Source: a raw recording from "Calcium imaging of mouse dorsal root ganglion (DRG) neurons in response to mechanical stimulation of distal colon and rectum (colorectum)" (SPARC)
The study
Mouse colorectum, spinal nerves and T12 to S1 DRGs are kept alive ex vivo, still connected, in 32–34°C Krebs solution. The collection was made to characterise how colorectal sensory neurons respond to mechanical stimuli (distension, mucosal shear) and chemical stimuli (acidic hypertonic solution, inflammatory soup), and where they lie in the ganglia.

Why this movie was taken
It is one of many routine recordings, not chosen for its content, and may be uneventful. L6 DRG, female mouse, 16.7 weeks, saline group. VGLUT2 neurons express GCaMP6f (brighter when calcium rises). The stimulus, inferred from the file name, is probably graded distension (15 to 60 mmHg); onset times are not recorded. Widefield. Top: fluorescence as deposited, reduced in size. Bottom: same field aligned, each spot's rise over baseline relative to its surroundings (black none, white 5%), lightly smoothed; it hides whole-field changes, and movement, focus shifts or debris can light it up; rings or crescents are probably dust. 175 frames, 0 to 34.8 s, one in 12 of 2100 kept, so brief events can be missed. Scale not recorded. Few of a ganglion's neurons serve the colon.

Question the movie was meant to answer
Do any neurons in this ganglion change calcium during the recording, and if so where and when?

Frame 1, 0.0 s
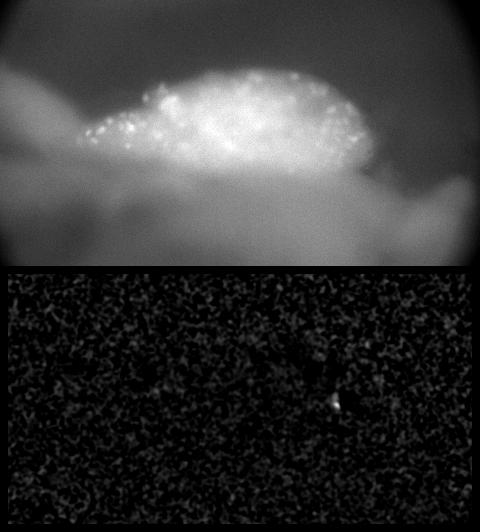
This L6 dorsal root ganglion houses the cell bodies of sensory neurons, each sending one axon branch to the periphery and another toward the spinal cord. A few of them serve the colorectum, which is still attached through its nerves. When distension stretches the gut wall, mechanosensitive endings there depolarise and fire. Spikes travel up the axon and can invade the soma, where voltage-gated calcium channels open and GCaMP6f in VGLUT2 neurons brightens. Pumps and buffers then clear the calcium, typically over a second or more. The probable graded distension would test which neurons respond and at what pressure; low- and high-threshold afferents should differ.

At the start, most of the ganglion shows no local calcium rise above noise. Individual somata stand out along its upper margin and at both tapering ends, while the centre is a diffuse glow from overlapping, out-of-focus cells. Their resting brightness reflects indicator level and depth as well as calcium, so bright cells are not necessarily active. One small spot, among the somata at one end, is already above baseline. It may be a neuron with ongoing or recent firing, but its lopsided shape beside a dark patch also fits slight tissue movement. Its time course should help separate these.

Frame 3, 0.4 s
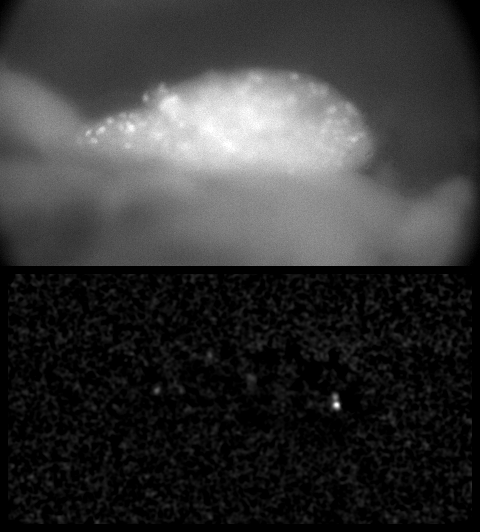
One neuron at the blunt end of the ganglion is holding raised calcium. Its signal forms a compact, soma-sized spot roughly 9% above its own lowest level, and over these 0.4 s that level stays flat within noise. The ganglion does not move, so the tissue shift I raised earlier is unlikely; a cell body kept loaded by continuing spikes fits better. A steady level means calcium entry and removal by pumps and buffers are roughly balanced. A fainter spot touching it also holds steady, perhaps a second neuron or part of the same cell.

A weak, compact spot lies near the bright cluster on the shoulder, and two weaker blurs appear in the diffuse upper and central region. They could be deeper neurons seen through overlying tissue, but the two blurs remain close to noise. Most of the ganglion stays quiet. With no stimulus time recorded, this activity could be spontaneous or evoked, and nothing yet shows that these cells serve the colon.

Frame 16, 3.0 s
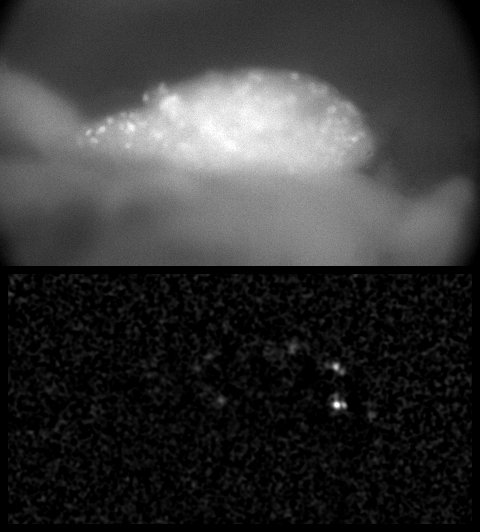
Several neurons at the blunt end raise their calcium almost together, just as the whole ganglion is tugged. From 2.6 to 2.8 s the ganglion shifts very slightly sideways and stays there. At 2.6 s a faint signal also appears among the somata nearer the upper margin; by 3.0 s it is a bright spot with a weaker neighbour, and the first active soma, already loaded, has gained a second bright spot beside it. Weaker, blurred rises appear along the upper ganglion, in the centre and at the rim.

DRG somata rarely synapse on one another, so near-simultaneous onsets suggest spikes arriving from a shared peripheral stimulus. A step of gut filling that pulls on the attached nerves while stretching afferent endings would explain both the shift and the calcium. The sideways shift is only about 1% of a soma's width, too little by itself to light the new soma so strongly, but a focus change cannot be excluded, and the blurred and rim signals may be optical. The earlier weak rise on the shoulder fades as the tissue moves.

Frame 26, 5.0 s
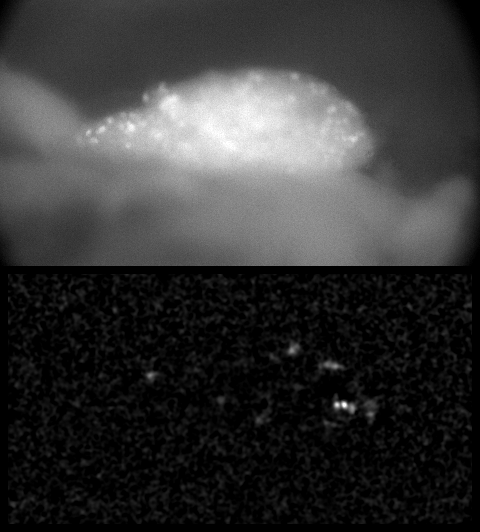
Calcium stays up in several neurons, on separate schedules, while the ganglion remains in its displaced position. At the blunt end, the second spot beside the first active soma climbs to match or exceed it by 3.4 s, reaching roughly 13% above its resting level, and the two stay bright to 5.0 s. A weaker third neighbour joins them. The neuron nearer the upper margin stays bright until about 4.4 s, then dims to a faint streak while the pair holds, and a soma on the upper rim strengthens to about 4.4 s and persists. A weak rise near the shoulder cluster builds to about 4 s.

Because the tissue is still, these differing time courses fit calcium better than movement: repeated spiking in the pair, and clearance in the upper-margin cell. They could be slowly and rapidly adapting afferents if a pressure step is being held. The third neighbour lies on a steep brightness edge where a slight shift mimics a signal, and the diffuse patch at the blunt tip could be a displaced tissue edge. The weak central rise fades.

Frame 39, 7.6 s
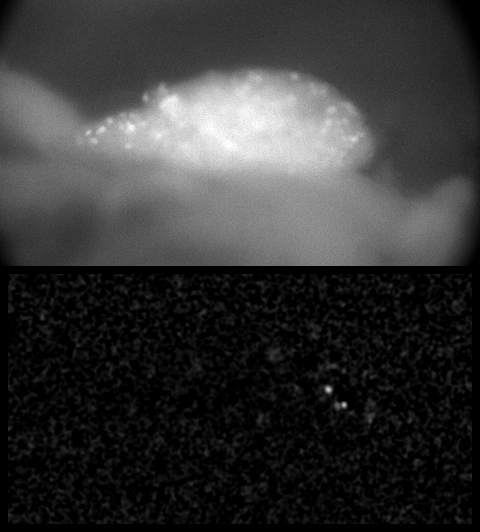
A new neuron at the blunt end loads with calcium just as activity elsewhere subsides. Its soma, lying between the bright pair and the upper-margin group, is barely visible at 6.4 s, distinct by 6.8 s, and by 7.6 s outshines both cells of the pair. A compact, round rise over about a second, while the ganglion is still held in one position, is strong evidence for spike-driven calcium entry rather than movement. It starts more than 3 s after the earlier group, too late for slow axonal conduction alone. If gut pressure is being held steady, a newly crossed threshold is unlikely; delayed recruitment by slow stretch of the wall, or spontaneous firing, fits better.

The pair dims unevenly: one cell declines gradually, while its partner dips at 6.4 s, partly recovers, then weakens again. The third neighbour and the rim soma weaken by about 6.4 s, and the shoulder rise lasts to about 7 s. The ganglion begins returning to its starting position only at about 7.4 s, so the earlier dimming is probably calcium clearance as firing adapts.

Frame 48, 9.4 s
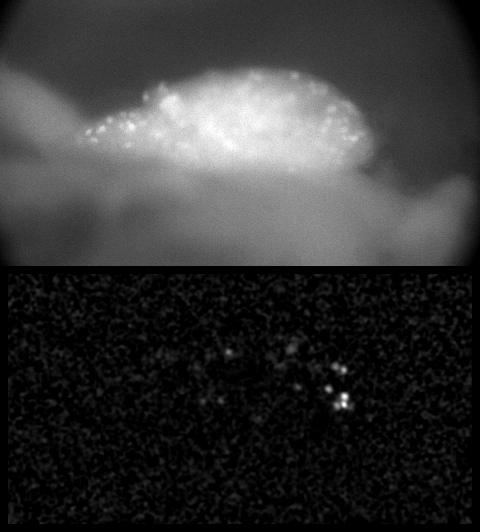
A second volley reaches the blunt end about 6.4 s after the first, again as the ganglion is tugged. By 8.4 s the tissue is back at its starting position and the pair has dimmed, one cell almost to background. Before the next tug, the first active soma rises again at 8.8 s, and a compact spot appears in the upper central ganglion; at rest, neither can be a movement effect. The neuron between the pair and the upper-margin group dims by 8.8 s, as expected if its firing slows and pumps catch up.

At 9.0 to 9.2 s the ganglion jumps more than twice as far as before. The other pair cell and the upper-margin group return at once, and a soma beside the pair, nearly silent during the first tug, loads steeply to become one of the brightest by 9.4 s. A second, stronger pressure step would explain this: the returning cell behaves like a low-threshold afferent, and the late joiner like one needing more stretch. Colonic contraction is less likely if the bath contained nifedipine, as in the published version of this preparation (PMC6513768). Weak central and rim rises remain uncertain.

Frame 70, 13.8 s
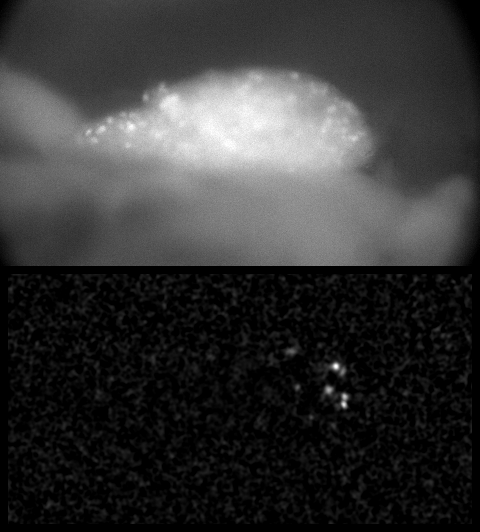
The active neurons at the blunt end take turns while the ganglion is held in its second displaced position. The late joiner peaks by about 9.6 s, decays almost to background by 11.6 s although the tissue does not move, then fires back up at 12.4 s and eases. Its lower neighbour, one of the original pair, stays bright throughout, while the first active soma keeps fading. The neuron between the groups regains calcium by 10.2 s, eases, peaks again at 12.4 s, then dims. One upper-margin soma is modest at 11.6 s, climbs from about 12 s to become the brightest by about 13 s and holds to 13.8 s. The upper-central spot peaks near 10.4 s and is gone by about 12.5 s, after some four seconds.

Such independent timing during a constant tug fits separate axons firing irregular spike trains, each soma summing calcium between slower clearance phases. If pressure is being held, the fading late joiner looks rapidly adapting and its steady neighbour slowly adapting, with spontaneous bursts on top. The clearest rises are roughly 5 to 12%.

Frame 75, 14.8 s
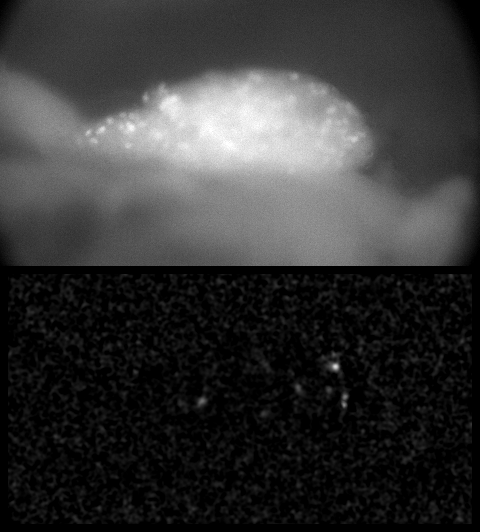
Calcium falls in most of the active blunt-end neurons as the ganglion relaxes toward its starting position, while one upper-margin soma stays loaded. The relaxation runs from about 13.8 to 14.6 s. Over the same second the neuron between the groups weakens, the upper-margin soma's close neighbour is almost gone, and the upper-rim signal fades. Of the two stacked cells, the steady one dims gradually, while the late joiner flares briefly at 14.0 s before fading. The end of a pressure step would remove the drive and let pumps clear the calcium. The upper-margin soma holds its level right through the relaxation, so its calcium depends neither on position nor on the tug; continued spiking probably sustains it.

Meanwhile a new rise appears far from this cluster, in the ganglion's centre toward the tapered end: barely visible at 14.4 s, clear by 14.8 s. Its blurred outline fits a deeper neuron beginning to fire, and the tissue has almost settled by then. A fainter spot inward of the blunt-end group persists from the previous interval. Slight refocusing may still explain the faint curved streak along the stacked cells.

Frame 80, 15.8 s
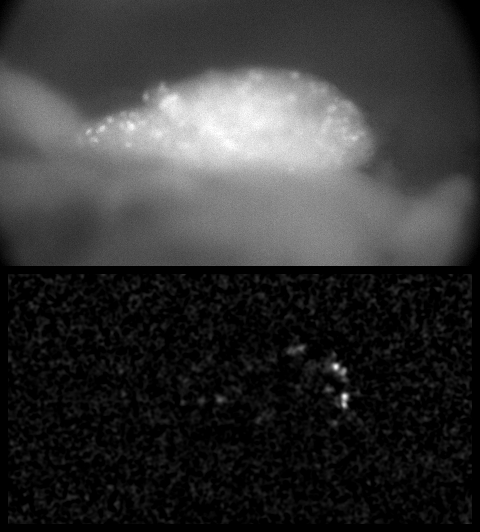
Several blunt-end sites brighten together again as a third, larger tug moves the ganglion. While the tissue rests from about 14.6 to 15.4 s, the stacked pair sinks to its minimum and the upper-margin soma alone stays strongly loaded. At 15.6 s the ganglion jumps further than in either earlier step; by 15.8 s the pair climbs steeply, the upper-margin soma's close neighbour reappears, and an elongated streak returns at the upper rim.

A third pressure step, about 6.4 s after the second as the second was after the first, would explain the shared volley. The regular interval and growing shift look more like a staged stimulus than colonic contractions. The jump is only about 3% of a soma's width, too small to brighten the compact somata much by sideways shift alone, but the rim streak is not soma-shaped and may be partly optical. The upper-margin soma is unchanged across the jump, better evidence for sustained calcium.

The central rise weakens, while faint spots come up at fixed places on either side of it. It and the first neighbour appear while the ganglion is at rest, so weak, deeper neurons are likelier than shifting tissue; the second appears only with the jump.

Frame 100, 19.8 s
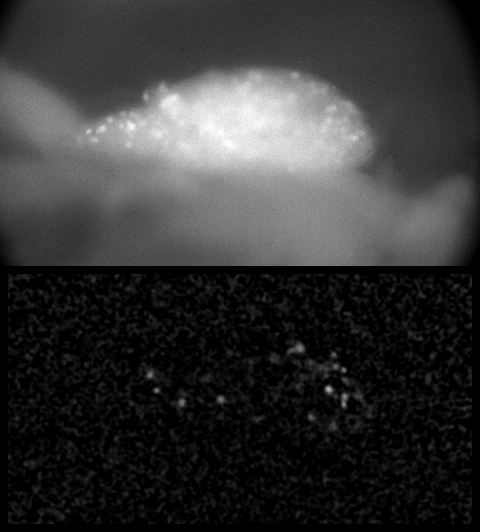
Calcium signals spread across more of the ganglion while the blunt-end cells wind down under a sustained tug. The ganglion stays in its third displaced position from 15.8 to 19.8 s, so gradual changes here are not sideways movement. The stacked pair peaks around 16.4 s, then declines unevenly, and the upper-margin soma fades to a weak spot by 19.8 s, as expected if firing adapts and pumps clear the calcium. Their neighbour, the neuron between the groups, goes the other way: it loads from 15.8 s, strengthens to about 18.4 s and is the brightest by 19.8 s. Opposite trends so close together mean separate spike trains.

Toward the tapered end, weak spots join at the shoulder by about 16.4 s and just inward of it by 18.4 s, and a central spot first seen before the tug brightens to about 17.2 s. That central spot keeps its place and outlasts the change in tissue position, so it is probably a deeper neuron. A second central spot came up exactly with the tug and may be either a low-threshold cell or an optical effect. If pressure is higher now, recruitment of higher-threshold afferents is possible, but slow spontaneous firing would look the same.

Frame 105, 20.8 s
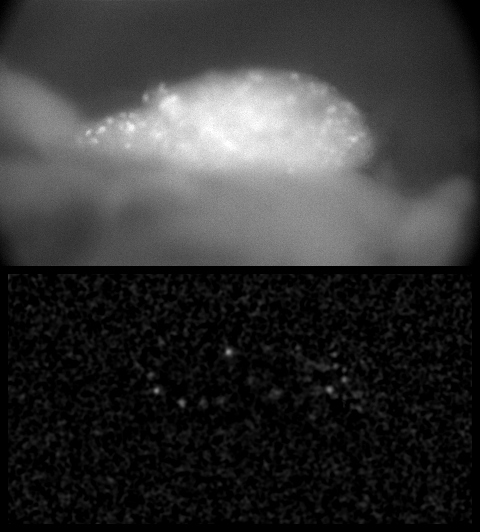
A neuron in the upper central ganglion, well away from the blunt-end cluster, starts loading with calcium just as the third tug ends. Its soma is barely visible at 20.0 s, clear by 20.2 s, and then brightens in place to become one of the strongest signals by 20.8 s. The rise continues smoothly while the ganglion relaxes from about 20.2 to 20.8 s, and most other signals fall, so spikes invading one cell explain it better than movement. It occupies the same place, within a fraction of a soma, as the spot that came and went between about 8.4 and 12.4 s, so the same neuron is almost certainly firing again. Neither episode starts with a tug, so its firing is probably spontaneous or only loosely tied to the gut.

At the blunt end, the neuron between the groups peaks around 20.0 to 20.2 s and then dims, while the stacked pair fades strongly by 20.8 s. Loss of drive at the end of a pressure step, followed by clearance, fits these falls. The rim signal and one central spot fade with the relaxation too and may be partly optical. Another central spot and the one inward of the shoulder persist through it, which favours real calcium there.

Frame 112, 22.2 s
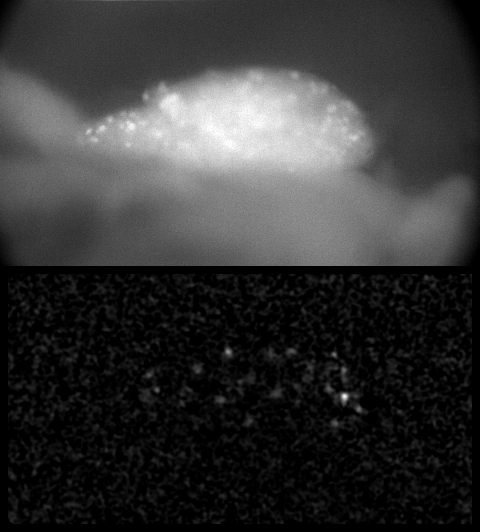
The late-joining blunt-end neuron becomes the strongest signal in the ganglion within about 0.2 s, as a fourth tug arrives. Before that the ganglion has been at rest for about a second, the neuron between the groups and the small soma near the upper margin have faded, as clearance would predict, and a compact spot near the blunt tip has emerged and persists. At 22.0 s the ganglion jumps by about as much as in the third step; the late joiner is barely detectable then, and by 22.2 s it outshines everything. It sits exactly where it was bright near 9.6 and 16 s, so the same cell has now answered three tugs, having been almost silent at the first and smallest.

That is how a higher-threshold stretch afferent should behave, if the tugs are pressure steps. A high-frequency spike burst could load it this fast, since GCaMP6f rises within a fraction of a second. Faint spots appear across the upper and central ganglion in the same instant; a shared volley and the jump itself could both contribute. The upper-central neuron is unaffected by the jump and has held its place for about two seconds, which strengthens the case for real firing there.

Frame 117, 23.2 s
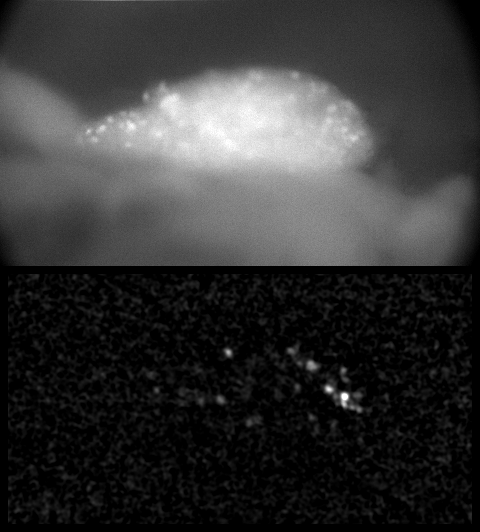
The late-joining neuron stays heavily loaded with calcium, which fits spikes still arriving faster than its pumps can clear each influx. Its compact soma reaches the 5% display ceiling by 22.4 s and stays there to 23.2 s; the underlying fluorescence is roughly 13% above its lowest level. The ganglion holds its fourth displaced position throughout. The sideways shift is far too small to produce a rise of this size, so calcium is much the likelier cause.

Other cells follow more slowly. The next soma inward climbs gradually from 22.6 s to become the second brightest, and a broader, blurred spot farther inward grows from 22.4 s, probably a deeper neuron. Since the tissue is still, these slow climbs probably reflect building spike trains. The steady cell of the original pair rises again with the step, but less than before, as if it were adapting or losing calcium entry with each repeat. The upper-rim signal peaks around 22.8 s, then eases. The string of spots toward the blunt tip could be adjoining somata or a displaced tissue edge, though its outermost spot was present before the jump. The upper-central neuron persists, while several weak central rises fade.

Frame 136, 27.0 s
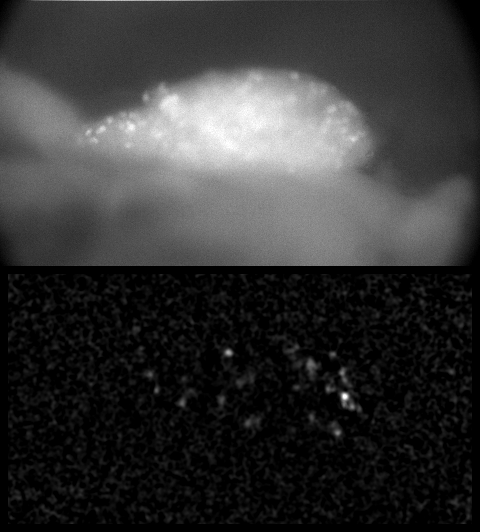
Two neighbouring blunt-end neurons now part ways, one staying loaded with calcium while the other clears it. The late joiner has stayed bright in place for nearly five seconds, dimming little by 27.0 s, as continued spiking under a held stretch would produce; in the second tug it faded within two seconds, so stronger drive may be overcoming its adaptation. The next soma inward is close to its peak by 23.6 s, holds with small fluctuations to about 26 s, then weakens at 26.4 s and is only a faint, broken patch by 27.0 s. That fall begins before the ganglion starts to move, so clearance after its firing slows or stops is the likely cause. The upper-rim signal also begins to fade just before the movement.

The upper-central neuron persists with only modest fluctuations some seven seconds after it appeared, making sustained firing likely. From about 26.8 s the ganglion begins to relax from its fourth tug, and at that moment a spot flashes near the ganglion's lower edge and several blurred signals change shape. These last changes are better read as tissue shifting back than as neurons starting to fire.

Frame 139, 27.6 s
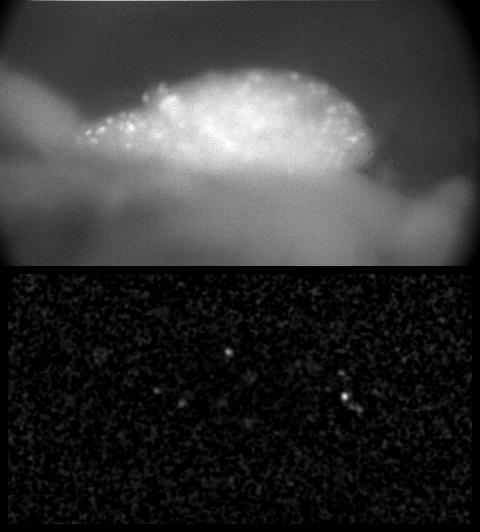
Two neurons keep their calcium high while most of the fainter signals disappear as the fourth tug ends. The ganglion relaxes from about 26.8 s and is nearly back at its starting position by 27.6 s. Through this the late joiner stays compact and in place, only slightly dimmer, and the upper-central neuron does not change. Their independence from position fits real calcium, held up by continued spiking or slow clearance.

By contrast, the lower-edge flash, the blurred inward spot, the upper-rim signal and several weak central rises weaken at 27.2 s and are near background by 27.4 to 27.6 s, and the steady cell of the original pair is fading too. Such a collective loss coincides with the return movement. Tissue or focus settling back is therefore a likely cause for the blurred signals, while the end of a shared pressure step would quieten any stretch-driven cells at the same moment. The two cannot be fully separated, since one event would produce both.

What remains besides is a small soma toward the upper margin, two faint spots toward the tapered end, and the string near the blunt tip. These survive the movement, so they are better candidates for active cells.

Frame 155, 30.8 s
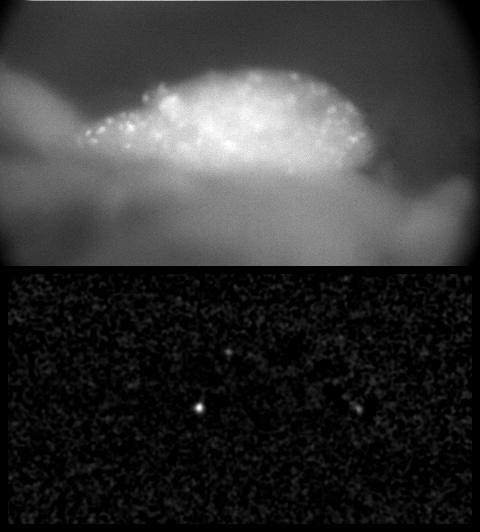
A neuron in the ganglion's centre, toward the tapered end, loads with calcium while the earlier active cells clear theirs. It is at most a trace at 29.2 s, clear by 29.8 s, and climbs in place to become the strongest signal by 30.8 s. This compact rise over a second or so happens with the ganglion completely at rest, so it is accumulating spike-driven calcium and not movement. It begins more than two seconds after the last tug has ended and was silent in all four, so recruitment by rising pressure is unlikely; spontaneous firing, or a delayed response to release of the gut, fits better.

The late joiner fades steadily from 27.6 s and is only a faint spot by 30.8 s. This slow decay in motionless tissue is what calcium clearance should look like as several seconds of firing wind down, perhaps with a few spikes after the stimulus. The upper-central neuron stays strong until 29.2 s, then dims too, on its own schedule. The string near the blunt tip resolves into two spots, and the outer one outlasts the inner, so adjoining somata now seem likelier than a single displaced edge.

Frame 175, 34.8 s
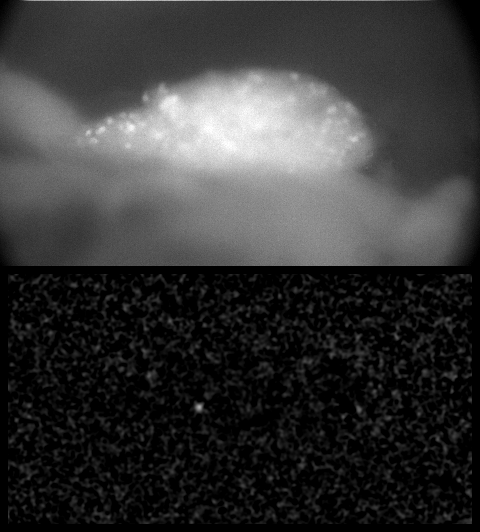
The ganglion grows quieter, but its last loaded neurons have not fully cleared their calcium. The central neuron is near its peak from about 30.8 to 32 s, declines slowly from there, and at 34.8 s still holds more than half its rise in the same place. A rise over about a second, a short plateau and a slow decline fit a spike train that winds down, with pumps then outpacing entry. The upper-central neuron sinks close to background by about 32.2 s, ending a signal of some twelve seconds.

Near the blunt tip, the outer soma keeps much the same level to the end, roughly 5% above its lowest; it looks weaker only because background noise rises in the last frame. The inner spot returns briefly around 31.4 s while the ganglion is motionless, so a short burst of firing is plausible.

Overall, several neurons fired at staggered times, mostly at the blunt end. Four tugs on the ganglion, each about 5 s long, probably mark the distension steps. The steady pair cell and the late joiner follow them, whereas the upper-central and central neurons do not. Without recorded pressure or a tracer, colonic origin is still an inference.

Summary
Each DRG soma reports its own axon's traffic. Spikes invade it, calcium enters through voltage-gated channels and GCaMP6f brightens; pumps and buffers then clear the calcium. In this L6 ganglion, the whole tissue is tugged slightly four times, from about 2.8 to 7.4, 9.1 to 13.8, 15.6 to 20.2 and 22.0 to 26.9 s. The shift grows over the first three steps, and each tug ends in relaxation. These probably mark four distension steps pulling on the attached nerves. A cluster of blunt-end neurons supplies most of the signals. One is already loaded at 0 s and fades over the first 12 s. Its neighbour brightens at every tug. A third, the late joiner, is almost silent at the first tug, loads at the other three, and decays by about 31 s after the last. An inward neuron loads at 6.4 s, midway through the first. An upper-central neuron fires from about 8.4 to 12.4 and 20 to 32 s, and a central one from about 29.5 s to the end, ignoring the tugs. Some blurred and rim signals follow the tugs and may be partly optical.

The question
Answered in part: several neurons change calcium, the clearest by roughly 5 to 14%. The strongest evidence comes from changes while the tissue is still: the inward neuron (6.4 s onward, with peaks around 12.4, 20 and 23.6 to 26 s), the late joiner's decays (9.6 to 11.6 and 27.6 to 31 s), an upper-margin soma (about 12 to 19 s, unchanged between tugs), the upper-central neuron and the central neuron. The neighbour that brightens at each tug is a good candidate for a distension response. Its rise is largest at the smallest tug and far exceeds what the measured sideways shift could produce, though focus change was not measured. Rim and shoulder signals remain doubtful. Pressure was not recorded and no tracer was used, so thresholds and colonic origin stay inferred.

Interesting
1. The ganglion may report its own stimulus. Onsets come every 6.4 s and each tug lasts about 5 s, matching the published protocol of 15, 30, 45 and 60 mmHg in 5 s steps (PMC6513768). Two other distension recordings of this ganglion show the same four shifts; a shear recording does not. Colonic contraction is unlikely if, as in that protocol, the bath held nifedipine. Confidence is high for distension, moderate for exact pressures; a synchronised pressure trace would settle it.

2. Two touching somata may have different thresholds. One answers all four tugs, as low-threshold muscular afferents do; the late joiner answers only the last three, as high-threshold ones do (PMC6513768). The late joiner's position also brightens briefly in the shear recording, so it may not be purely stretch-driven. Confidence is low to moderate; repeat the steps in random order with a calcium-independent fluorophore.

3. Active neurons cluster at the blunt end. In other L6 ganglia, high-threshold afferents gather caudally (PMC6513768), but which end is caudal here is unknown. Coupling through satellite glia, which increases in colonic inflammation (PMC4602093), is less likely in a saline animal, and the cells' separate timing argues against it. Better focus at that end could also explain the clustering: at another depth of this ganglion, responses to distension are spread widely. Confidence is low; combine colonic tracing with optical sectioning.

